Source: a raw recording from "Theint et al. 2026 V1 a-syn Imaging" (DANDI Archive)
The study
The authors inject primary visual cortex (V1) of Thy1-jRGECO1a mice with alpha-synuclein pre-formed fibrils, which seed aggregates like those of Lewy body dementias, or with a control solution, and image the awake mice through a cranial window over the following months.

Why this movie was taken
It is one of many recordings made to compare spontaneous and visually evoked activity; nobody chose it for what it shows. Awake, head-fixed, upper layers of V1, 3 months after injection; fibrils or control is not stated. jRGECO1a is a red calcium indicator that brightens when neurons and their processes fire; aggregates are not reported. Left: fluorescence. Right: rise above baseline (dF/F against each pixel's 30th percentile, smoothed, 0 to +68%), same field; faint flickering grain is photon noise. By protocol, gratings drifting in one of 8 directions were shown to the opposite eye for 1 s, with 3 s of gray between; onsets and directions are not in the file. 150 frames, 0 to 59.6 s, 0.4 s apart, each averaging 4 raw frames (10 Hz), so fast events are blurred. Excerpt of a longer recording; rigidly aligned, but depth motion remains. Pixels 1.1 µm; the picture may be rotated or mirrored.

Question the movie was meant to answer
Which cells in this field change in fluorescence while gratings are shown, when, how strongly, and do any change together or repeatedly?

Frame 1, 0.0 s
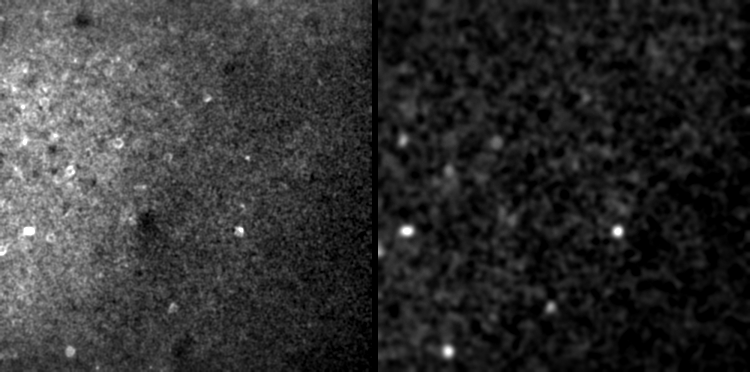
This is a population of neurons in the upper layers of mouse V1, mostly excitatory pyramidal cells if Thy1 drives expression as it usually does. When such a cell spikes, voltage-gated channels admit calcium, jRGECO1a binds it and brightens, and fluorescence then falls quickly as calcium is pumped out: in V1 of anaesthetised Thy1-jRGECO1a mice it halves in about 0.11 to 0.18 s [PMC6181368]. Many V1 neurons are known to prefer particular grating directions, so a given drift should recruit only a subset; locomotion and arousal also modulate firing. The recording asks which cells respond, and whether alpha-synuclein seeding alters this activity, though this animal's treatment is unknown.

Several somata appear as rings, because the indicator largely stays out of the nucleus, set in a haze of labelled dendrites and axons. The dark, unlabelled patches are probably blood vessels.

Activity is already sparse and uneven. Three well-separated neurons stand far above baseline: one among the crowded bright somata, one isolated in the dimmer tissue, and one filled-looking soma well away from both. A fourth, outside the crowd, and two in the crowded region are moderately raised, by about 40%, and a few others weakly so. Most visible somata and the neuropil are near baseline. The active cells were probably firing just before or during this frame, but one frame cannot tie them to a grating or show that they fire together.

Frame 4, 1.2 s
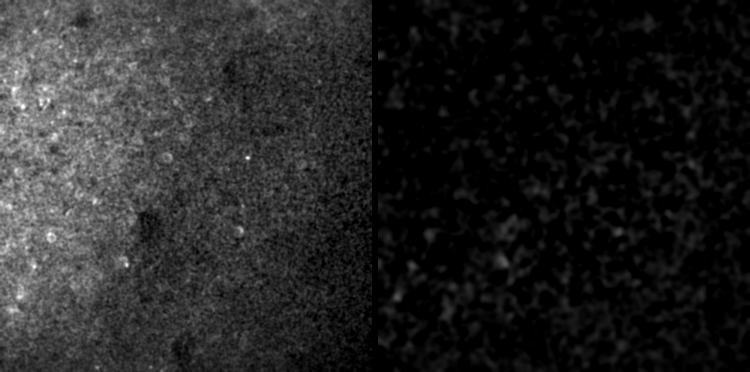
The bright episode ends within this 1.2 s, at a pace that calcium clearance alone can explain. The isolated neuron stays strongly raised at 0.4 s, drops at 0.8 s and is near baseline at 1.2 s, while its soma remains visible, dimmer. With a signal that halves in under 0.2 s, as reported for Thy1-jRGECO1a lines, most of a transient can vanish between two frames.

The bright neuron in the crowded region and the filled-looking soma, which lose much or most of their signal by 0.4 s, therefore need only have stopped firing. Several other somata sink from view, including a ring that had brightened at 0.4 s. Their resting fluorescence barely exceeds that of the labelled neuropil around them, so a silent neuron can fade into the haze without leaving focus. The vascular patches and other fixed landmarks keep their contrast, which argues against a large shift in depth, although a small one remains possible.

At 0.8 s two somata low on the crowded side rise by 40 to 50% and fade again, probably a brief turn of firing by other cells.

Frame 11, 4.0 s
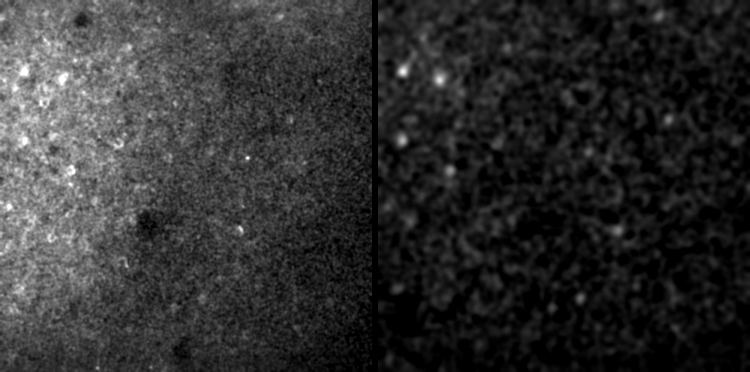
The population leaves its quiet spell, and small groups of neurons become active in succession. At 2.4 s three separated somata rise, including one beside a dark, probably vascular patch and one ring near mid-field; both have largely faded by 3.2 s. By then two neurons in the crowded region are strongly raised. One falls steadily through 3.6 s to 4.0 s and looks like a ring again; its partner stays high until 3.6 s, then declines. These graded decays, while neighbouring somata stay in view, fit jRGECO1a losing calcium after spiking better than a focus shift.

At 4.0 s two other somata in the same region stand out, one new and one that rises again after dimming at 3.6 s.

Such turnover means different cells fire at different times, not one synchronous burst. The strong pair may share an input, such as a grating they both prefer, but spontaneous or arousal-driven firing is equally possible. Only repeats could separate these.

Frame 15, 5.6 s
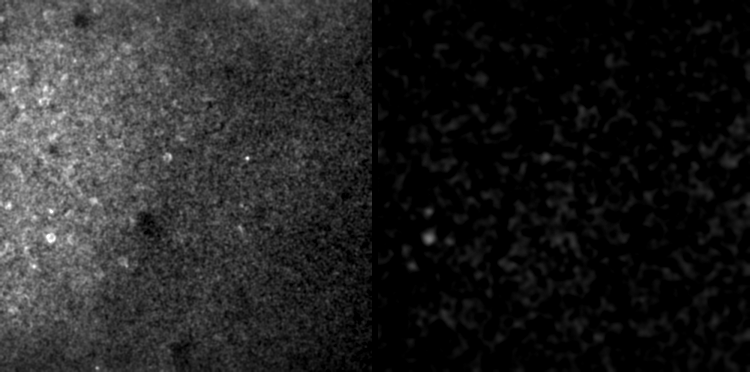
Activity in the crowded group winds down while other neurons take brief turns, one of them probably for a second time. The four somata prominent at 4.0 s dim together by 4.4 s, when the isolated neuron in the dimmer tissue jumps from weakly raised to about 65% above baseline. It was probably firing, as calcium accumulating in the soma would explain that rise, and it is near baseline again at 4.8 s, a loss jRGECO1a can complete in 0.4 s once spiking stops. The same neuron was bright at 0.0 to 0.4 s, so its return after about 4 s matches the grating cycle, a first hint of visual drive that one repeat cannot establish.

At 4.8 s a soma low on the crowded side rises by about 45%. At 5.2 s a mid-field ring and one of the four earlier somata rise modestly, then both drop. By 5.6 s fluorescence has sunk across the field, neuropil included, from a shared fall in input or from tissue movement. Against that decline, one ring-shaped soma in the crowded region strengthens from 5.2 s and may be firing.

The turnover at 4.0 s therefore continues as single-cell turns, and no group yet repeats together.

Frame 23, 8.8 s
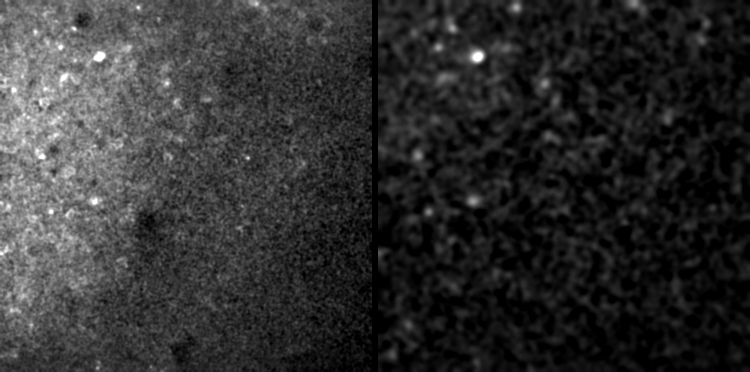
The population becomes active again, and two neurons return together about one grating cycle after their last turn. The ring that strengthened at 5.6 s is near baseline at 6.0 s, as clearance allows. By 6.8 s two neurons in the crowded region are strongly raised; both had also been raised from 2.8 to 4.0 s. One stays high through 7.6 s, joined by two neighbours and an isolated neuron in the dimmer tissue that climbs from 6.8 to 7.6 s and then declines. The other fades by 7.6 s, is strong again at 8.0 to 8.4 s, and falls by 8.8 s. A further neuron rises from weak at 7.2 s, dips at 8.0 s and is the strongest in the field at 8.4 to 8.8 s, as expected when renewed spiking adds calcium faster than it is cleared.

These staggered courses suggest overlapping but separate firing. The pair's return after 4.0 s is what a grating-driven response would produce, though a preference for one direction would not bring both back to the very next grating. The second neuron's two peaks, 1.6 s apart, cannot both follow grating onsets, so a sustained or offset response, or spontaneous firing, must contribute.

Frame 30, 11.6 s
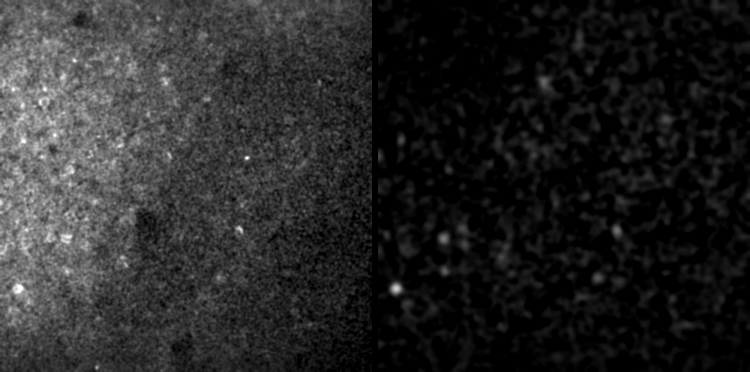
One neuron now gives a clear, graded calcium transient, while activity passes from the earlier cells to others. The neuron that peaked at 8.8 s falls through 9.2 s to near baseline by 9.6 s, as two adjacent somata outside the crowd rise in turn, one at 9.2 s and the other at 9.6 s.

By 10.4 s a crowded-region neuron is strongly raised, with a faint streak leaving its soma that may be a calcium-filled dendrite. It fades stepwise through 10.8 and 11.2 s to near baseline at 11.6 s, remaining a ring through 11.2 s. With the nucleus still in view this is calcium falling, and because it takes longer than jRGECO1a clearance alone is reported to need in such mice, the neuron's spiking probably tapered off rather than stopping at once.

A distant soma is also strong at 10.4 s but follows a different course, dipping at 10.8 s, recovering at 11.2 s and staying raised at 11.6 s. Renewed firing would explain this, although its switching between ring and filled outlines leaves room for some depth motion. The pair's shared peak is not yet evidence of a common grating input.

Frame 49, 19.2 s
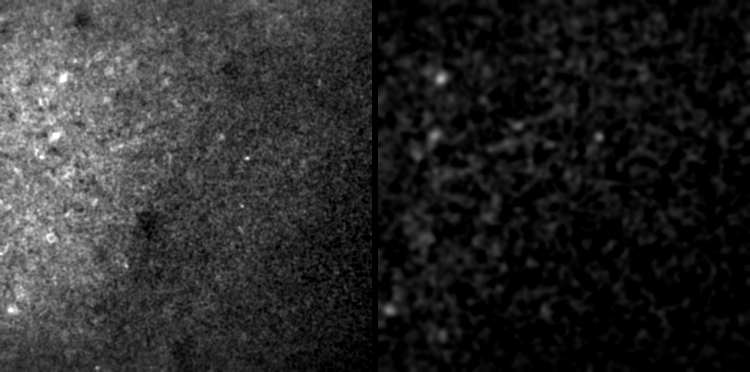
The population keeps passing activity between small, changing sets of neurons, and several cells now return at intervals near the 4 s grating cycle. The distant soma that stayed raised at 11.6 s is near baseline at 12.8 s. A close neighbour peaks at 12.4 s, is dim at 14.0 s, peaks again at 16.0 to 16.4 s beside another bright soma, and is rising once more at 19.2 s. Two crowded-side somata, one at the field's edge and one below it, rise together at 13.2 s, one by about 65%, and together again at 17.2 s, 4.0 s later. The isolated neuron in the dimmer tissue is weakly to moderately raised at 12.4 s and again from 15.2 to 16.0 s.

Returns of about 4 s in separate cells are what repeated gratings would produce, although a slow rhythm in arousal or in tissue movement could imitate them. Neuropil sinks at 14.4 to 14.8 s, rises broadly at 15.2 s and is low again by 16.8 s, perhaps through shared visual or arousal-related input.

A crowded-region ring is strong at 16.0 to 16.4 s, already falling at 16.8 s, and near baseline by 18.0 s. At 19.2 s two crowded-region somata stand out, one of them active before, but streaked neuropil suggests tissue movement, so their firing then is uncertain.

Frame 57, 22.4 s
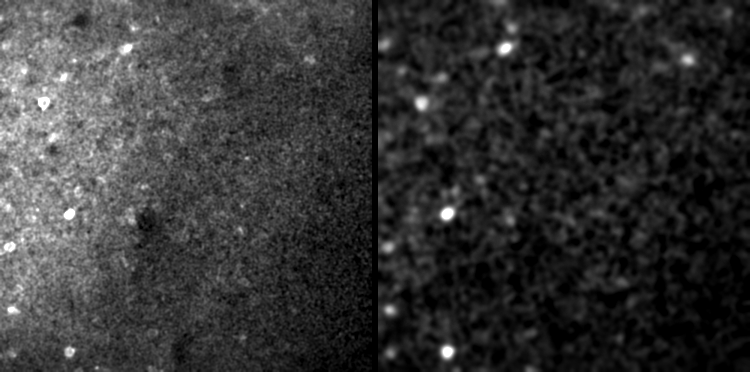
The network shifts from near silence to joint activity: after about 3 s with only weak or modest, scattered signals, at least seven separated somata become strongly raised together by 22.4 s, with several weaker ones. Of the two uncertain crowded-region somata at 19.2 s, one is lost by 19.6 s and the other weakens, which brief firing explains as readily as movement. A mid-crowd ring stays modestly raised from 20.4 to 20.8 s, then falls.

Two of the strong somata make the case for firing. They were already visible as rings at 22.0 s, near baseline or weakly raised, then brightened within 0.4 s, as a spike burst loading jRGECO1a with calcium would do. Another pair was not evident beforehand, and some mid-field rings vanish as the burst appears; silent neurons are hard to see against the labelled neuropil, so neither needs a change of focus.

This is the broadest co-activation since the first frame. A grating preferred by these neurons, or an arousal-linked input, could recruit them together, but without onset times neither is favoured.

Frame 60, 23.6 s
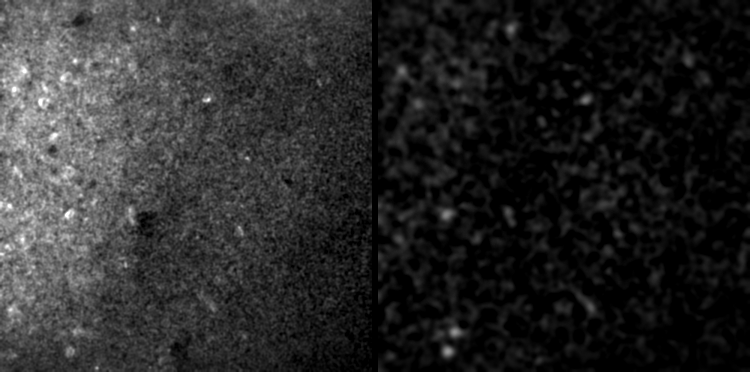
The joint activity breaks up over 1.2 s, with the neurons leaving it at different rates. The soma farthest down the crowded side stays strong at 22.8 s, then weakens through 23.2 and 23.6 s while its ring remains in view, as expected when spiking tapers off and calcium is pumped out. Another crowded-region ring had already weakened by 22.8 s and then fades slowly. An isolated neuron in the dimmer tissue and one soma at the crowded edge instead peak at 22.8 s, the latter with a streak that may be a dendrite, so recruitment was probably loose rather than synchronous.

One of the strong somata disappears within 0.4 s, and another drops abruptly at 23.2 s and recovers slightly. Calcium can clear that fast from jRGECO1a once spiking stops, so these cells may simply have left the burst earlier. By 23.6 s most remaining signals are weak, though elongated outlines near the vascular patch suggest some movement. A brief shared input remains plausible.

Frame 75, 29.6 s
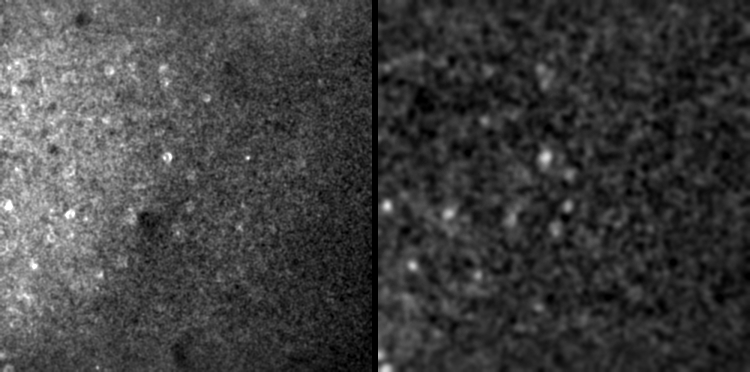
The population returns to turns by a few neurons at a time, in a rapid relay, and one cell becomes a strong candidate for repeated firing. Two somata far down the crowded side are strong at 24.4 s, a crowded-region neuron from 24.8 to 25.6 s, and the mid-field ring at 25.6 to 26.0 s. At 26.0 s a soma cut by the field's edge and an isolated ring in the dimmer tissue rise together. The isolated ring stays raised to 27.6 s and is lost by 28.8 s; so long a plateau needs continued spiking, because jRGECO1a would otherwise have cleared.

The mid-field ring is near baseline at 26.4 s and at most moderately raised afterwards, then strong again at 29.2 s and already falling at 29.6 s. Its soma stays in view between peaks, so calcium entry explains the rises better than refocusing. The spacing is close to the 4 s grating cycle, but two peaks without known onsets cannot establish visual drive.

At 29.6 s the neuropil shows its broadest rise so far, and several somata, including the edge soma seen at 13.2 s, stand about 50% or more above baseline. Shared input or arousal is the likelier cause, with tissue movement possible.

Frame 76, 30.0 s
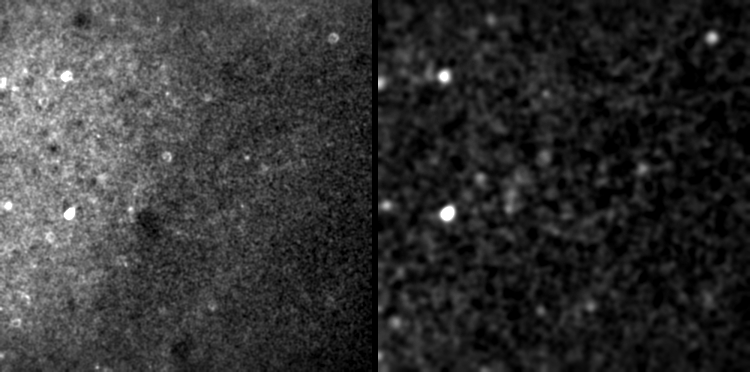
One crowded-region neuron probably fires a strong burst here, and two cells that were active together one grating cycle ago return. The crowded-region soma was already in view and moderately raised at 29.6 s, then becomes the strongest in the field, as spikes loading jRGECO1a with calcium would make it. It also took part in the burst at 22.4 s.

The isolated ring far off in the dimmer tissue and the soma at the field's edge rise together, as they did at 26.0 s. This return after 4.0 s fits the grating cycle. A second crowded-region soma becomes strong too, though it was not evident before and could be firing or entering focus.

Several somata of 29.6 s fade within 0.4 s, and the mid-field ring drops to weak while staying visible. Such losses are within reach of calcium clearance in this indicator, so they do not require a depth shift. The neuropil rise collapses as quickly, as expected if a brief shared input to the population had ended, although tissue movement cannot be excluded.

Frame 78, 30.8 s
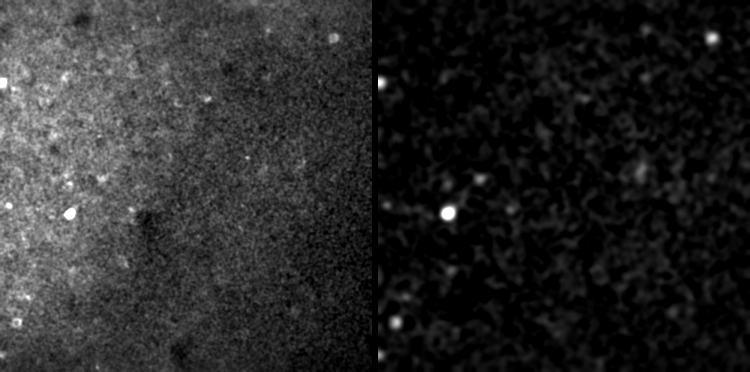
The strongest crowded-region neuron holds its calcium high for the full 0.8 s, near its 30.0 s level while neighbours change around it. With an indicator that clears this fast, such a plateau points to continued spiking, and strengthens my reading that it fired. The isolated ring in the dimmer tissue also stays strong, so it too was probably active.

The other cells keep separate time. The second crowded-region soma falls to moderate at 30.4 s and near baseline by 30.8 s, the pace expected of calcium clearance. The soma cut by the field's edge instead strengthens by 30.4 s and stays high, alongside the isolated ring. A soma farther along the crowded side, weak to moderate until then, is strongest at 30.8 s as a visible ring, so calcium entry probably explains it.

The mid-field ring fades from view and the faint neuropil rise disappears, as they would once a shared input had ended. Staggered onsets argue against one synchronous burst, but a shared grating remains possible.

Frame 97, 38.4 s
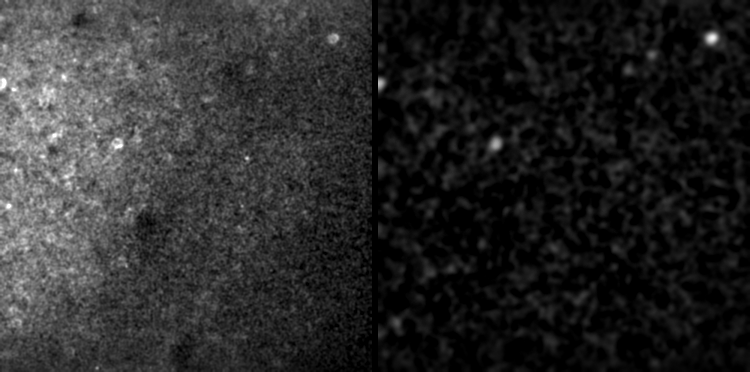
The population quietens but does not fall silent, and the neurons that return tend to do so at the same point of a 4 s cycle. By 32.0 s all the strong somata of 30.8 s have faded. At 32.8 s several crowded-side cells are raised, led by the edge soma and its lower partner that rose together at 13.2, 17.2 and 29.6 s. They fade by 33.2 s, and at 34.4 s somata and neuropil on the crowded side sink below baseline, through a shared fall in input or tissue movement. One crowded-side soma then stands strong at 35.2 to 35.6 s, and the edge soma of the 32.8 s pair is raised once more at 37.6 s.

At 38.0 to 38.4 s the isolated ring and the other edge soma, cut by the field, are raised again with a crowded-region ring. They rose together at 26.0 and 30.0 s, so this is their third joint appearance at the same phase of the cycle, after missing the turn expected near 34 s. Skipping a grating is what direction-tuned neurons would do, though changing arousal could have the same effect. Fixed landmarks keep their contrast throughout, so a returning focal plane is a weaker explanation than firing.

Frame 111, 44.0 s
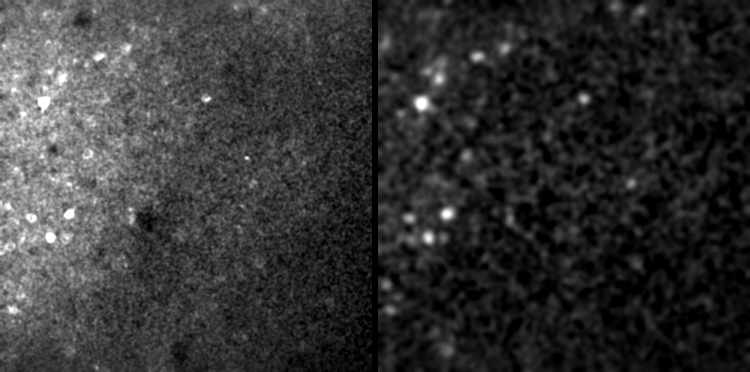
After several small turns the network produces its broadest somatic co-activation so far: between 43.2 and 44.0 s at least eight somata rise together, mostly in the crowded region, where neuropil also brightens slightly. The strongest gives a good case for firing. It stays in view as a ring near baseline from 39.2 to 43.2 s, then looks filled and far brighter, as spike-driven calcium loading jRGECO1a would do. One neuron in the dimmer tissue likewise brightens from a faint, already visible soma. The lower crowded group was less evident beforehand.

Three of the strongest somata also took part in the burst at 22.4 s, so part of one ensemble has returned. The interval of 21.6 s is not a whole number of nominal 4 s cycles, so a common lock to grating onset is unlikely for this group. An arousal-linked input or recurrent excitation among connected cells could recruit it; shared input and firing fit the repeat better than chance refocusing.

Before this, separate neurons are strong at 39.6 and 41.6 s, and the edge soma and the isolated ring rise together again at 42.0 to 42.8 s, 4 s after 38.4 s, while the rest of the field stays fairly quiet.

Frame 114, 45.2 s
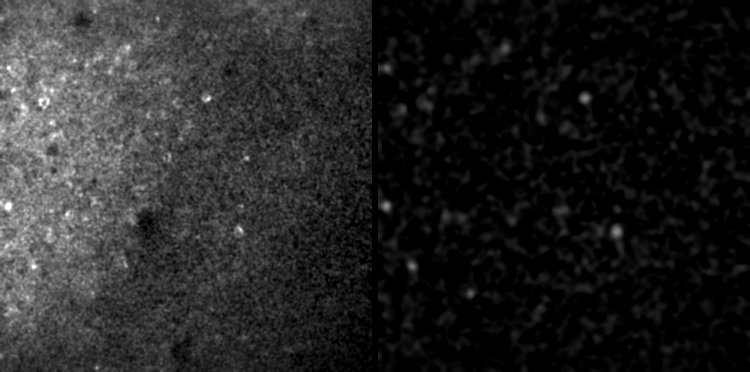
The co-activation peaks and then breaks up, with neurons leaving it at different rates. The strongest crowded-region neuron remains at its maximum at 44.4 s, drops by 44.8 s as its ring reappears, and is near baseline at 45.2 s with that ring still in view. This order supports real firing: spikes load the soma with jRGECO1a-bound calcium, then clearance follows. A lower crowded neuron also peaks at 44.4 s and fades, whereas its neighbour is already weakening then and is lost by 44.8 s, so the group was not strictly synchronous. The neuron in the dimmer tissue stays strong to 44.8 s and moderately raised at 45.2 s, suggesting longer firing.

Neuropil brightens faintly across the field at 44.4 s, then sinks by 45.2 s, as it would when shared input ends, with tissue movement possibly deepening the fall. An edge soma stands out from 44.8 s and its lower partner joins weakly at 45.2 s, the same two that rose together at 32.8 s. One soma beyond the vascular patch is moderately raised too. These later risers are separate from the burst.

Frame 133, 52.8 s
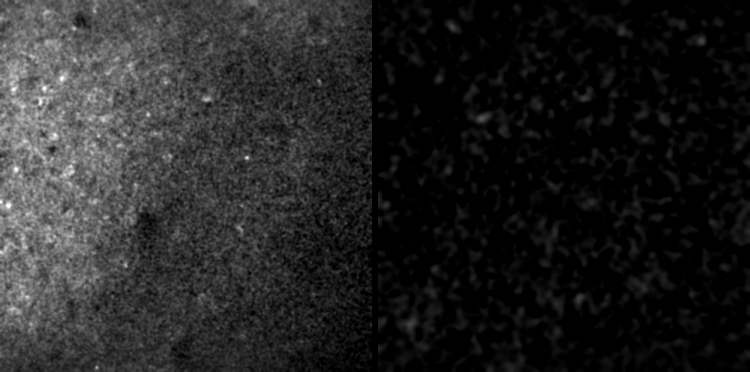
The population winds down through two further turns and then goes quiet. The edge soma beside the crowded group is by far the strongest at 46.4 s, stays high at 46.8 s with the isolated faraway ring, which rises by over 50%, and both are near baseline by 47.6 s. They last rose together at 42.0 to 42.8 s, so this pair again returns after 4 s, which argues for a shared, cyclic drive more than for movement.

The neuron in the dimmer tissue is moderately raised at 45.2 s, lost at 46.4 s and raised again at 47.6 s, then fades; two short spells of firing would explain this.

At 49.2 to 49.6 s one soma low on the crowded side becomes strong, together with one beside the vascular patch and several weaker cells, and all are lost by 50.0 s. That lower soma is the one that rose with an edge partner at 13.2, 17.2 and 32.8 s. From 50.0 s only weak to moderate signals remain. The edge soma and faraway ring do not return near 50 s, as they also failed to near 34 s. Several somata, including a prominent crowded-region ring, stay in view near baseline to 51.6 s, so lost focus does not explain the quiet.

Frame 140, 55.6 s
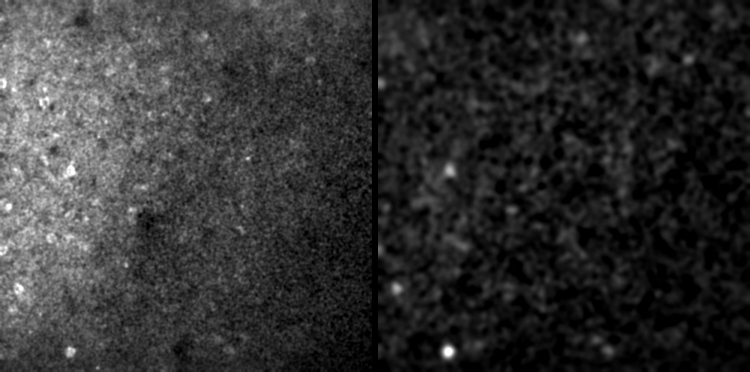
The population leaves its quiet spell through separate turns by a few neurons, some of which have fired at this point of the cycle before. A mid-field soma, already in view near baseline at 52.8 s, brightens at 53.2 s, is strong at 53.6 s, and is near baseline again by 54.4 s while still faintly visible. That graded rise and fall fits a short spike burst loading jRGECO1a, then calcium clearance. A crowded-region soma peaks with it at 53.6 s. So does a soma low on the crowded side that also rose near 4.8, 21.6 and 36.8 s: about every 16 s, or four grating cycles. If the directions run in a fixed order, such spacing could mark two opposite drifts of one preferred orientation.

At 54.0 s the edge soma is strong again, this time without the faraway ring. By 54.8 s a different soma, far down the crowded side, becomes strong and stays so through 55.6 s, which suggests sustained firing. It last held high from 22.4 to 24.4 s, 32 s earlier. At 55.6 s a crowded-region ring rises too, amid slight neuropil brightening that could be shared input or movement.

The shared 53.6 s peak could reflect a common grating, but the later, longer response shows no single population-wide onset.

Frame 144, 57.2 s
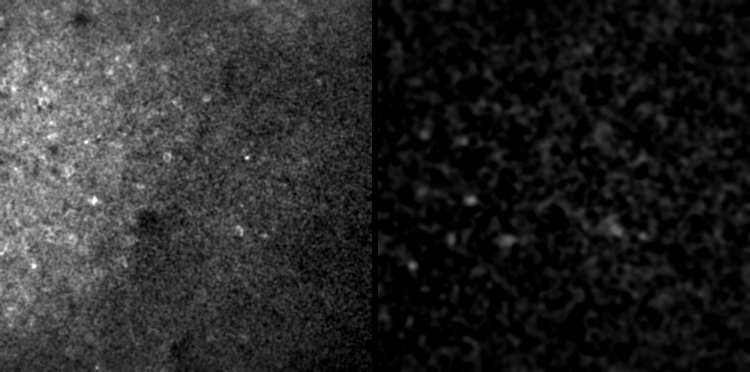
The population passes activity through a few neurons with offset timing, then quiets by 57.2 s, and part of this relay repeats one seen 32 s earlier. At 56.8 s a crowded-region neuron flares from little visible soma; it is the cell that was strong from 24.8 s, and both times the isolated neuron in the dimmer tissue and the crowded-region ring are raised beside it. Eight gratings at 4 s each take 32 s, so the same direction coming round again would explain the return, if the order of directions is fixed.

The soma far down the crowded side holds its calcium high from 54.8 to 56.4 s while the cells in view around it change, which supports sustained firing. Its loss at 56.8 s is quick but within reach of jRGECO1a clearance once spiking stops. The isolated neuron becomes strong at 56.4 s, then weakens stepwise to 57.2 s as its ring stays visible, probably as its spiking tapers off. The crowded-region ring raised at 55.6 s dips, looks filled at 56.4 to 56.8 s, then returns to a near-baseline ring, as a second burst would make it do.

The neuropil rise at 55.6 s vanishes within 0.4 s, which fits a brief shared input or movement.

